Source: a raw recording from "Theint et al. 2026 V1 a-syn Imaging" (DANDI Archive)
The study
Thy1-jRGECO1a mice were injected in primary visual cortex (V1) with alpha-synuclein pre-formed fibrils, which seed aggregates, or a control solution. They were then imaged awake through a cranial window over the following months, to model cortical pathology of Lewy body dementia.

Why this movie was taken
It is one of many sessions of spontaneous or visually evoked activity, not chosen for what it shows; it may be uneventful. Awake head-fixed mouse 122, upper layers of V1 (depth not given), 4 months after injection; fibrils or control is not stated. Left: two-photon fluorescence of jRGECO1a, a red calcium indicator that brightens in firing neurons and their processes; it does not report aggregates. Right: same field, dF/F against each pixel's 30th percentile, 0% (black) to +60% (white); faint flickering grain is photon noise. By protocol, gratings in one of 8 directions drift for 1 s, then 3 s of gray; onsets and directions are not in the file. Clip 0 to 59.6 s, 150 frames, each averaging 4 raw frames (10 Hz), so about 0.4 s apart. Pixels 1.1 µm. Rigidly aligned, smoothed; motion in depth and bleaching uncorrected. View may be rotated or mirrored.

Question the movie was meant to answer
Which neurons and processes, if any, change in fluorescence while gratings are shown, when, and where in the field?

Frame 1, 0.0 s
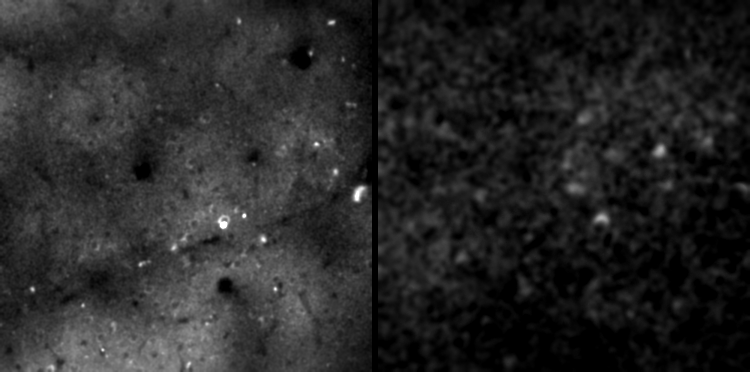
The tissue is upper-layer V1 in an awake mouse, a dense mesh of dendrites and axons (neuropil) with neuronal cell bodies embedded in it and blood vessels passing through. Thy1 drives jRGECO1a mainly in excitatory neurons. Each spike opens voltage-gated calcium channels, and the sensor brightens as calcium binds, then fades as calcium is cleared, falling by half in roughly 0.1 to 0.2 s in such mice under anesthesia (PMC6181368). V1 neurons typically prefer particular grating directions, so each one-second stimulus should recruit a sparse, changing subset, on top of spontaneous and arousal-related firing. Seeded alpha-synuclein could alter that activity, but this mouse's treatment is unknown and aggregates are not reported here.

At this moment the network is mostly quiet. Neuropil dF/F is only slightly raised, and a few soma-sized spots stand out modestly, mostly in the middle of the field. One is a ring-shaped soma abutting the very bright body beside the in-plane vessel, and others overlie faint rings, as expected for somata whose nuclei exclude the sensor. These cells may have fired recently, though one frame cannot separate that from noise. The round voids are probably vessels seen end-on. Bright puncta without dF/F are probably static; jRGECO1a is known to accumulate in lysosomes in these lines (PMC6181368), so brightness alone does not mean activity.

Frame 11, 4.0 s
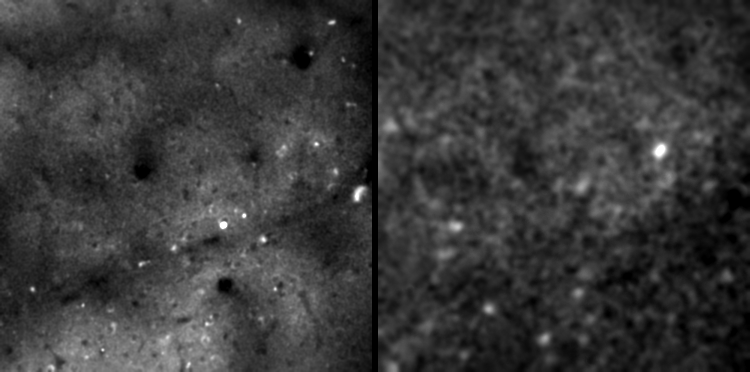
The network dips and then enters a more active state. Neuropil first falls to a field-wide low at 0.8 s, about 12% dimmer than at 0.0 s, and recovers by 1.6 s. A stronger rise begins at 3.6 s below the in-plane vessel and on the right, and by 4.0 s covers most of the field, most clearly its upper and middle parts. One neuron among the bright puncta right of centre then reaches the top of the scale, with its ring-shaped soma visible in the raw image. A soma that bright has probably fired a burst, with calcium entering faster than it is cleared. This same cell was modestly raised at 0.0 s and fell back in between, while other single somata brightened weakly around 1 to 3 s.

The neuropil rise suggests many dendrites and axons active together. The static bright puncta neither brighten nor blur with it, so a depth shift is unlikely to explain it. A grating or arousal could drive it; the 4 s spacing of this cell's two rises fits the protocol, but two instances are not evidence of locking.

The ring beside the bright body is raised again at 1.6 s and has faded by 4.0 s, probably a neuron whose calcium has cleared, while the body itself stays unchanged.

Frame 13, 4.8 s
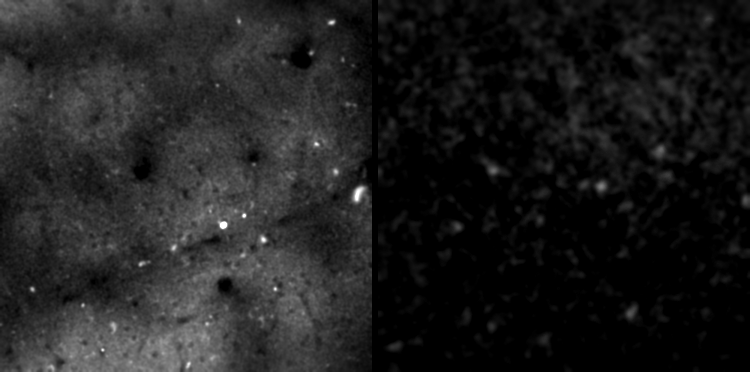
The broad active state lasts to 4.4 s and then ends abruptly, with neuropil fluorescence falling by about 9% by 4.8 s. At 4.4 s the neuron right of centre is still strongly raised, upper neuropil stays elevated, and a few somata brighten, including one beside the round vessel left of centre and several lower in the field. This looks like sparse recruitment of individual cells.

By 4.8 s dF/F falls nearly everywhere, to baseline or below in the lower field, and the rings of the active somata dim with it. The bright puncta and vessel outlines stay as sharp as before, so the tissue has probably not changed depth. Less calcium in neuropil and somata explains the fall better. It is not too fast: jRGECO1a in these mice loses half its signal in 0.1 to 0.2 s (PMC6181368), so a neuron that stops firing can lose most of it between two frames. The brightest neuron's decay is therefore probably real. The coherent end of the neuropil signal suggests that a shared input to dendrites and axons stopped, though whether a grating or an arousal change did this is not shown.

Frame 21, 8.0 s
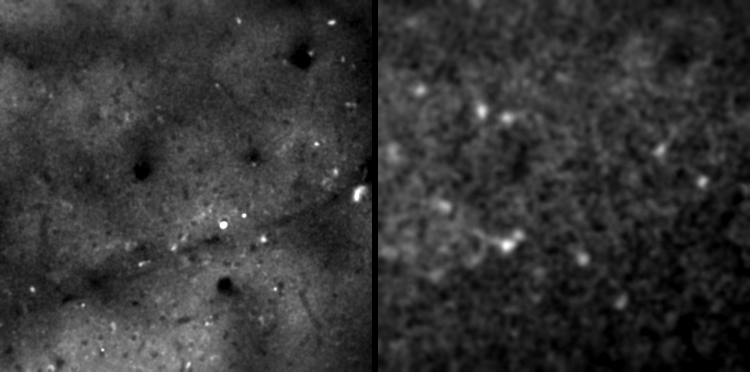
The network passes through a few seconds of sparse firing, with different neurons active in turn, before neuropil activity rises broadly again. At 5.2 s a ring-shaped soma just beyond the round vessel below the in-plane vessel flares amid neuropil raised only in that lower part. A soma in the lower left, bright from 5.6 to 6.4 s, has faded by 6.8 s, while another right of the lower round vessel brightens at 6.4 to 6.8 s and is faint by 7.6 s. Such staggered rises and declines in single cells fit spike-driven calcium entry and clearance.

Between 7.6 and 8.0 s, dF/F climbs over much of the upper, middle and left neuropil. Several left-side somata light up, including a close pair above the in-plane vessel with a short streak, possibly a dendrite. The broad rise comes about 4 s after the previous one, which makes a visual drive more plausible, though arousal linked to each trial could produce the same spacing. The bright puncta again stay constant, so tissue movement is not needed to explain it.

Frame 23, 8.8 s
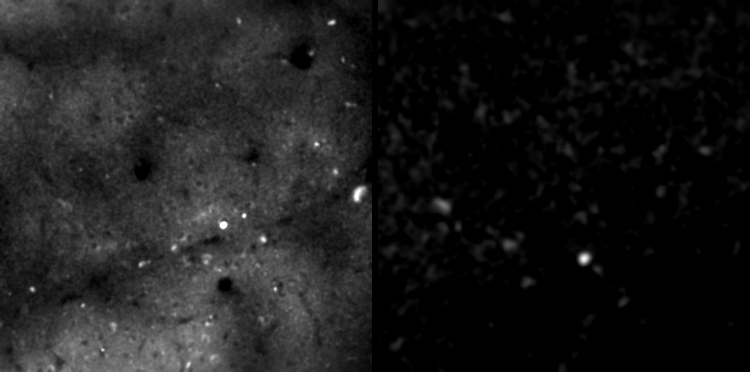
Several neurons peak or decline before the broad neuropil signal drops abruptly, by about 11% within 0.4 s. A ring-shaped soma between the in-plane vessel and the round vessel below it is modestly raised at 8.0 s and reaches the top of the scale at 8.4 s, consistent with a burst of spikes. In the left-side pair, one soma stays very bright while its neighbour and the attached streak fade. Two somata higher up also decline by 8.4 s, so these cells do not share one time course.

By 8.8 s neuropil dF/F is near or below baseline almost everywhere. Puncta and vessel outlines keep their sharpness and brightness, so the fall is probably a loss of calcium signal in dendrites and axons rather than a change of depth. The cell near the round vessel stays bright, and a left-side soma remains moderately raised, so they are probably still firing while the surrounding input falls away. Both broad rises so far have lasted under a second and ended within 0.4 s, as a response to a brief stimulus might. The 4 s recurrence could also come from arousal on each trial, so it does not yet establish visual drive.

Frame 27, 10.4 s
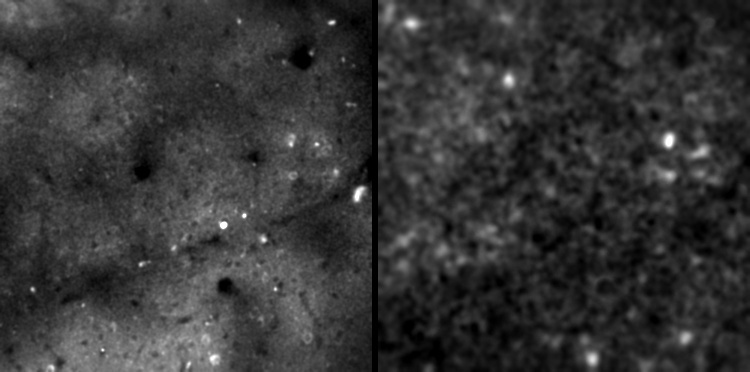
The field falls to its lowest level yet, then recovers as a new set of neurons becomes active. At 9.2 s dF/F is below baseline almost everywhere, with neuropil fluorescence 20% lower than at 8.4 s, yet the bright puncta keep their full brightness. Dimmer light or a lost focal plane would have dimmed them too, so the neuropil itself has probably lost calcium: a brief, network-wide drop in activity below its usual level, perhaps from inhibition or withdrawn input after the preceding response.

By 10.0 s neuropil is back above baseline, most clearly on the left, and a soma among the right-hand puncta has jumped to the top of the scale. By 10.4 s it is still bright, and ring-shaped neighbours beside and below it have brightened, as have two somata in the upper left and two near the lower edge. These local increases exceed the diffuse recovery, so they probably reflect spiking.

The cell near the round vessel stays dim after the field recovers, so its calcium has cleared. This rise comes only about 2 s after the last, so neuropil activity does not follow a simple 4 s pulse; it may include a rebound or spontaneous firing.

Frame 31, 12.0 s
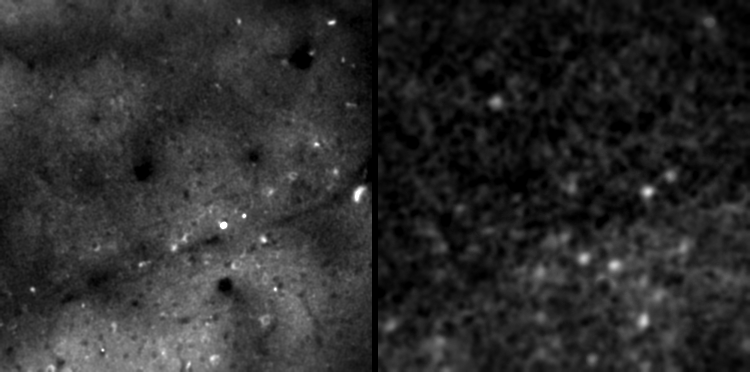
Activity passes between neurons, then shifts toward the tissue below the in-plane vessel. The right-hand group active at 10.4 s fades over about a second, and its brightest soma nearly disappears from the raw image by 12.0 s. Because the sensor decays faster than that, firing probably tapered rather than stopped at once. A soma near the lower edge stays at the top of the scale through 11.2 s while the surrounding neuropil dims, then declines, so it probably fired a sustained burst. Another, up and left of the left round vessel, peaks only at 10.8 s. Above the in-plane vessel on the left, two neighbouring somata brighten in turn at 11.2 and 11.6 s; they lie about 35 µm or more from the pair active near 8 s and are different cells.

Neuropil rises modestly at 11.6 s. By 12.0 s it stays raised below the vessel, with several bright somata including two beside the round vessel, but falls above it. The puncta on both sides of the vessel do not change with this split, so it probably reflects regional input rather than tilting tissue. The spacing again approaches 4 s, keeping visual drive possible.

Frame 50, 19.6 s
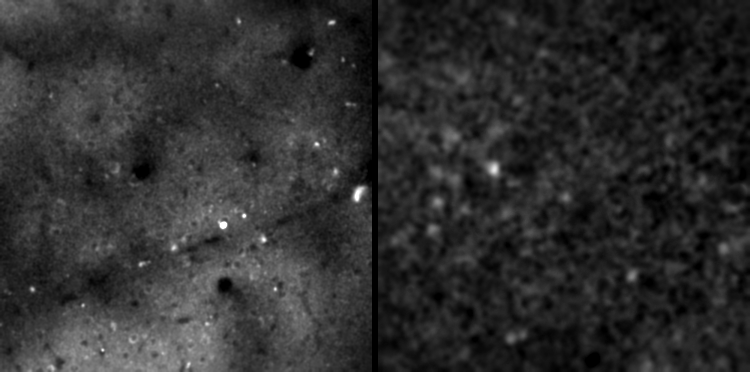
V1 passes through two more cycles of broad depression and recovery, with different neurons active after each one. The neuropil is largely below baseline at 13.2 s, especially below the in-plane vessel, and almost the entire field is at 17.2 s, the deepest low so far. Around 14.4 s several ring-shaped somata flare above and left of the left round vessel, with an elongated source nearer the in-plane vessel. At 15.2 s a soma just above that vessel on the left, the same cell that peaked at 11.6 s, tops the scale. By 16.0 s most have faded while neuropil rises diffusely above the vessel. At 18.4 s a more scattered group brightens, a soma beside the lower round vessel tops the scale at 18.8 to 19.2 s, and one beside the left round vessel stands out at 19.6 s. These separate local rises probably reflect spiking.

Broad elevations near 4, 8, 12 and 16 s, each followed by a drop about a second later, now strengthen the 4 s rhythm. Lesser rises at 14.0 and 18.0 to 18.4 s fall between them. The rhythm matches the trial cycle. Static puncta stay constant through the lows, which argues against movement, changing light or blood absorption and for real swings in neuropil activity, driven by the gratings or by trial-linked arousal.

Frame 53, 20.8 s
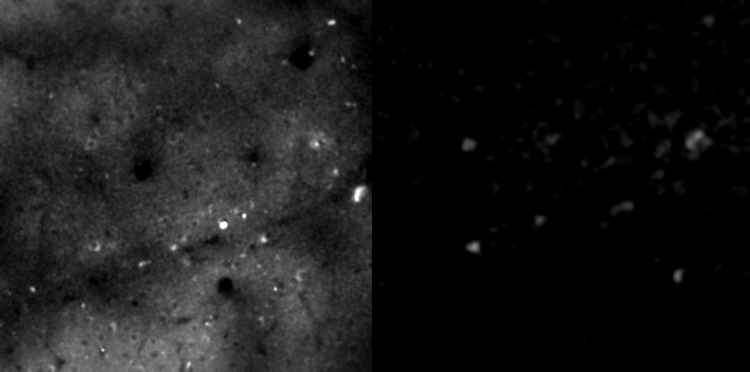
V1 passes through a fifth cycle of broad rise and collapse, about 4 s after the last, while a few neurons brighten independently. Neuropil is modestly raised at 20.0 s, mainly above the in-plane vessel, as the soma beside the left round vessel fades. By 20.4 s a cell among the right-hand puncta nears the top of the scale with weaker neighbours, and a ring-shaped soma just above the vessel on the left, the one that fired at 15.2 s and already slightly raised at 20.0 s, peaks. Both rises precede the full collapse, so they probably reflect spiking.

Neuropil drops first below the vessel at 20.4 s, then almost everywhere by 20.8 s. The two sides of the vessel may therefore receive input that ends at slightly different times, since nothing in the static structure suggests a tilt. Several faint rings stand out more clearly as the neuropil around them dims. The soma newly bright above and left of the left round vessel is one of these; it rises above its own baseline, so it is probably beginning to fire against the general fall. Five cycles near 4 s strengthen a trial link, and the absence of any matching focus change makes a neural origin more likely.

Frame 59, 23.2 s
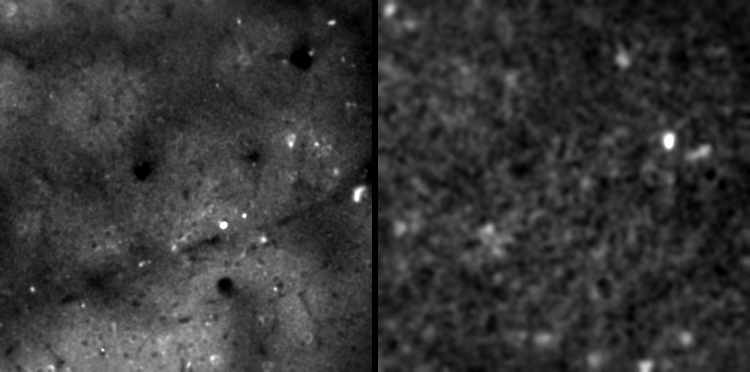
The V1 network falls to a quiet floor, recovers weakly, then rises across almost the whole field between 22.8 and 23.2 s. While the rest of the tissue darkens further, the soma above and left of the left round vessel brightens at 21.2 s and is almost gone by 21.6 s. That is a brief calcium transient at the network's low point, and the sensor's fast decay is enough to explain how quickly it ends.

A soma just below the small right round vessel brightens at 22.0 s, peaks at 22.4 s and fades by 23.2 s, consistent with spiking and clearance.

At 23.2 s the right-hand soma that led at 10.0 s again reaches the top of the scale, with the same elongated neighbour and scattered cells near the upper and lower edges also raised, so these probably fired. The neuropil rise roughly continues the 4 s rhythm. It adds more signal where the sensor is brighter, unlike uniform stray light, and leaves the bright puncta unchanged, unlike a change in laser power or focus. Synchronous input to many dendrites and axons remains the better explanation.

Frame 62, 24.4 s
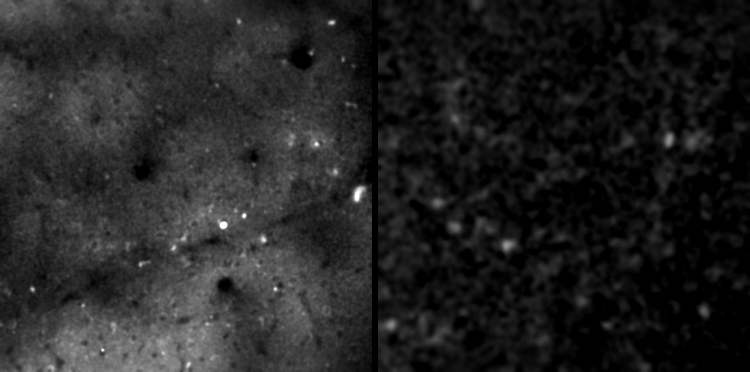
V1 goes through a sixth rise, but this time the neuropil only falls back to its average level, leaving a row of neurons active above the left part of the in-plane vessel. At 23.6 s neuropil rises further above that vessel but already falls below it on the right. The signal then drops by about 8% to 24.4 s, about 4 s after the last fall began, without reaching the floors seen at 9.2, 17.2 and 21.2 s. The split again points to regional differences in input.

Within the row, several somata are raised at 23.6 s. One near the left edge peaks at 24.0 s, another fades steadily, and one closer to the vessel, the brighter member of the pair seen at 8 s, appears at 24.0 s and persists at 24.4 s. Such different time courses within a darkening field probably reflect spiking and calcium clearance.

The bright right-hand soma also declines in steps. Two lower-edge cells strengthen at 23.6 s, and one has vanished by 24.0 s, which a sensor with a half-decay of 0.1 to 0.2 s allows once firing stops. A compact source between the two upper round vessels, with faint branch-like extensions, appears only at 23.6 s, probably a brief transient in a soma and its dendrites.

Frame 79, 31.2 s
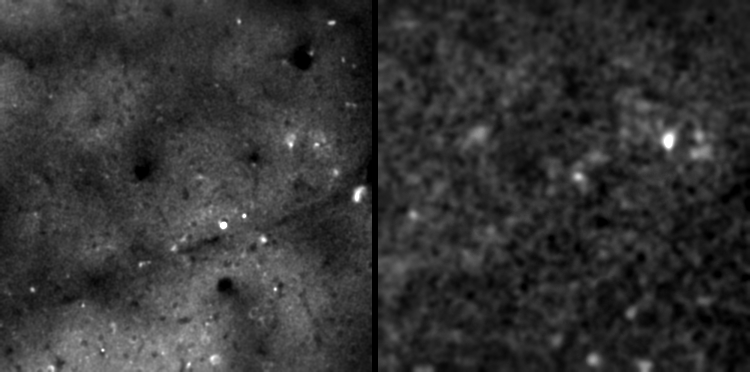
V1 holds a modestly active plateau, then collapses late and recovers, so the 4 s rhythm loosens here while individual neurons brighten on their own schedules. Neuropil is raised mainly above the in-plane vessel at 25.6 s, evenly by 26.8 s, and more below it at 28.0 s. By 28.8 s the left half is below baseline while the right lingers, and by 30.0 s almost the whole field is. The changing geometry of the fall suggests regional inputs ending at different times.

A soma above the in-plane vessel on the left tops the scale at 25.2 s. One between the two upper round vessels is bright from 26.4 to 28.0 s. Another just below the in-plane vessel, the cell that burst at 8.4 s, peaks at 28.0 s and is still raised at 28.8 s. At 29.2 s a lower-field soma flares as the surrounding neuropil falls.

At 30.0 s the ring-shaped soma above and left of the left round vessel flares alone in the dark field, and has faded by 31.2 s. It also lit during the 21.2 s low, and the tissue shows no focal shift at either time, so spiking is the likelier cause. As neuropil recovers at 31.2 s, the right-hand soma bright at 23.2 s again reaches the top of the scale, suggesting renewed firing.

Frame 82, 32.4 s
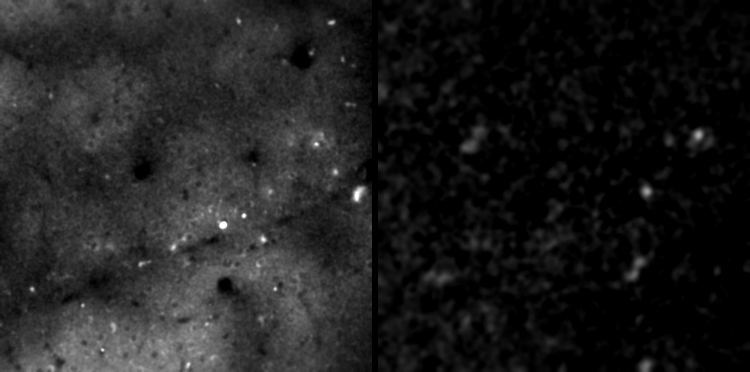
V1 briefly recruits a scattered set of neurons, then the field sinks again, about 2.5 s after the 30.0 s low and about 4 s after the fall at 28.4 to 28.8 s. At 31.6 s, while neuropil is still raised, several soma-sized sources light up together: a few above and left of the left round vessel, others near the left edge, and two near the lower edge. The overall pattern closely resembles that at 23.6 s, 8 s earlier, with the same right-hand soma and the same two lower-edge cells. A recurring set like this suggests shared input, and a stimulus or arousal response is possible. Most of those on the left have faded by 32.0 s, as quickly cleared calcium would.

Two longer events also point to spiking. The bright right-hand soma holds to 31.6 s, then dims over two steps, and a lower-edge soma peaks at 31.6 s and declines more slowly, so it probably kept firing.

At 32.4 s neuropil is near or below baseline almost everywhere, yet a neighbour of the right-hand soma, a cell between that group and the in-plane vessel, and an elongated source below the vessel stand out. They are probably neurons firing as the rest of the network quiets.

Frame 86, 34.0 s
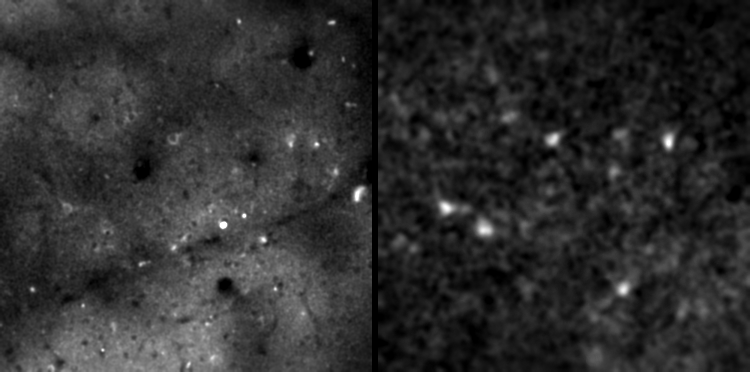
V1 stays at its floor until 33.2 s, then recovers over the next 0.8 s as several separate neurons light up. The three sources that stood out at 32.4 s do not last. The right-hand neighbour and the cell near it are gone by 32.8 s, consistent with the sensor's fast decay once firing stops, while part of the elongated source lingers to 32.8 s.

At 33.6 s the right-hand soma that was bright at 31.6 s rises again. A ring-shaped soma above and right of the left round vessel and two left-side neurons above the in-plane vessel also brighten. One of those two fired at 25.2 s and, more weakly, at 8 s, but neither belongs to the close pair seen then. All strengthen by 34.0 s, as expected if spiking continues to bring in calcium. A soma beside the lower round vessel becomes bright only at 34.0 s, so recruitment is staggered.

The neuropil rise is again unaccompanied by any change in the static puncta, so it probably reflects returning activity rather than returning focus. It follows the previous rise by about 3 s, off the 4 s spacing. A second, later rise within the trial cycle, like those at 10, 14 and 18 s, is possible, as is spontaneous firing.

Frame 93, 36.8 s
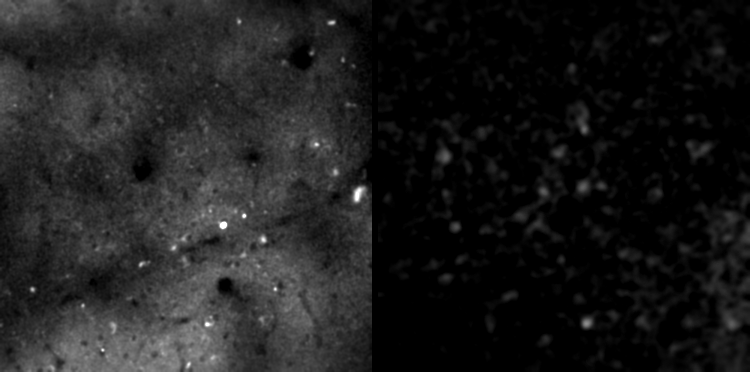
V1 finishes its 33.6 s burst of firing with each neuron dimming on its own schedule, then sinks to a shallow low by 36.8 s. The right-hand soma and the upper of the two left-side neurons are already fading at 34.4 s, while the lower one peaks and persists to 34.8 s. The soma just below the small right round vessel that was active at 22.4 s peaks at 34.4 s and declines over the next 0.8 s. A lower-edge soma reaches the top of the scale only at 34.8 s and stays bright at 35.2 s, so it probably fired later.

Neuropil behaves differently. At 35.2 s it is raised below the in-plane vessel and dark above it. By 36.0 s this has reversed, with several upper somata modestly raised. The puncta on the two sides do not see-saw with it, so regional input is more likely than rocking tissue. At 36.0 to 36.4 s, three cells that brightened together at 4.0 to 4.4 s are modestly raised again: one beside the left round vessel, one above the in-plane vessel on the left and one near the lower edge. The interval is 32 s, the length of eight trials, which hints that a grating has been repeated, though one match could be chance. The low at 36.8 s comes roughly 4 s after the last, so the rhythm persists.

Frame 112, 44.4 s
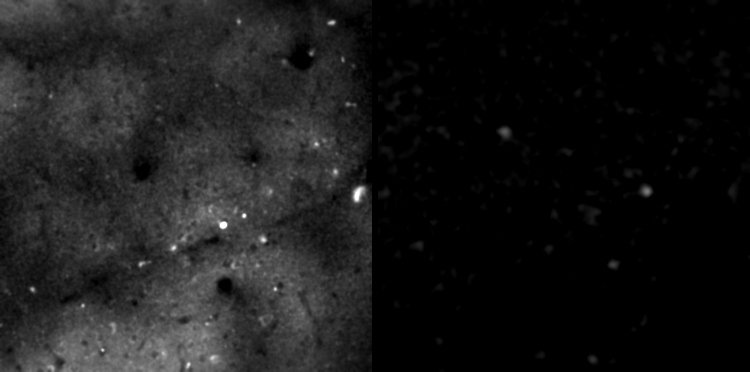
V1 passes through two more cycles of rise and fall, with lows at 40.8 and 44.4 s extending the 4 s rhythm from 36.8 s, and a largely different set of neurons lights up in each rise.

At 38.0 s, with neuropil raised mainly in the middle and lower field, a soma just below the small right round vessel flares. It is gone by 39.2 s, when three somata above and left of the left round vessel and two near the lower right and lower edge stand out. At 40.4 s neuropil recovers for a single frame, and three somata above the left part of the in-plane vessel or just below it brighten. All three were active at 8.0 to 8.4 s, and this second 32 s recurrence, the length of eight trials, makes a repeated grating more likely. At 42.4 s one soma near the right edge tops the scale in a quiet field.

The lower-edge soma is most informative. It fades almost completely at 40.8 s, is already raised at 42.0 s while neuropil stays low, and tops the scale at 42.8 to 43.6 s, so it fired anew. Its peaks near 34.8, 38.8 and 42.8 s are 4 s apart, as a stimulus-linked neuron's would be. A ring-shaped soma right of the lower round vessel also flares at 43.2 s. Three modest somata remain at 44.4 s.

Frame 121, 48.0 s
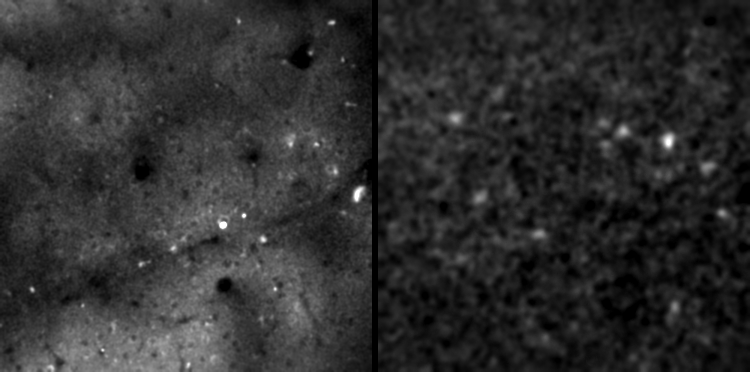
V1 recovers from its floor, takes a modest extra dip out of step with the 4 s rhythm, then rises again as a right-hand group of neurons becomes active. Neuropil returns first below the in-plane vessel at 44.8 s and more broadly by 45.6 s. The repeatedly active lower-edge soma is bright at 45.6 s and dim by 46.4 s. That is only about 2.4 s after its last peak, so not all of its firing keeps the 4 s spacing seen from 34.8 to 42.8 s.

At 46.8 s the upper and right neuropil drops below baseline, yet several left-side somata bright at 46.4 s stay raised, probably with firing continuing. All are largely gone by 47.2 s. One, below and left of the left round vessel, is back at 48.0 s, probably firing again.

The right-hand soma that fired at 10.0, 23.2, 31.2 and 34.0 s flares at 47.2 s, while surrounding neuropil is still low, with a short streak beside it that may be a dendrite. By 48.0 s it remains at the top of the scale and neighbours have joined, so it probably fired before the broad rise.

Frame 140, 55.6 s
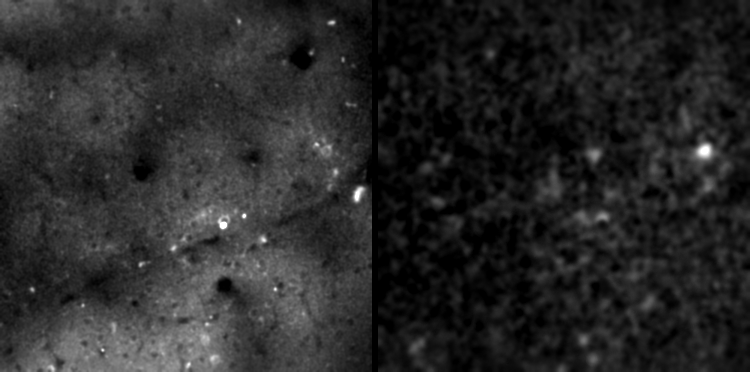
V1 makes its broadest rise of the movie at 48.4 s, then passes from a clustered burst in the right-hand neurons to isolated firing elsewhere, and ends quiet with one cell strongly active. The 48.4 s pattern resembles that at 16.0 to 16.4 s, 32 s or eight trials earlier. Neuropil falls at 48.8 s, first below the in-plane vessel, and rises again above it at 49.2 to 49.6 s. The soma that led at 48.0 s has largely faded by 49.2 s, when several neighbours peak, with faint oblique streaks that may be dendrites. At least four hold their positions and dim together by 50.0 to 50.4 s, as calcium is cleared. A cluster near the lower right brightens at 50.8 s.

At 52.0 to 52.8 s one ring-shaped soma just above the in-plane vessel on the left tops the scale within quiet neuropil; it is weaker at 53.2 s and gone by 54.4 s, strong evidence of a sustained spike burst. The same cell peaked at 20.4 s, again 32 s earlier, though it also fired at 11.6 and 15.2 s. The repeatedly active lower-edge cell peaks at 49.2 and 53.2 s and is dim between, 4 s apart again. These recurrences together favour stimulus-linked firing.

At 55.6 s a right-hand soma bright at 49.2 s tops the scale again while surrounding neuropil stays low, so it probably fired anew.

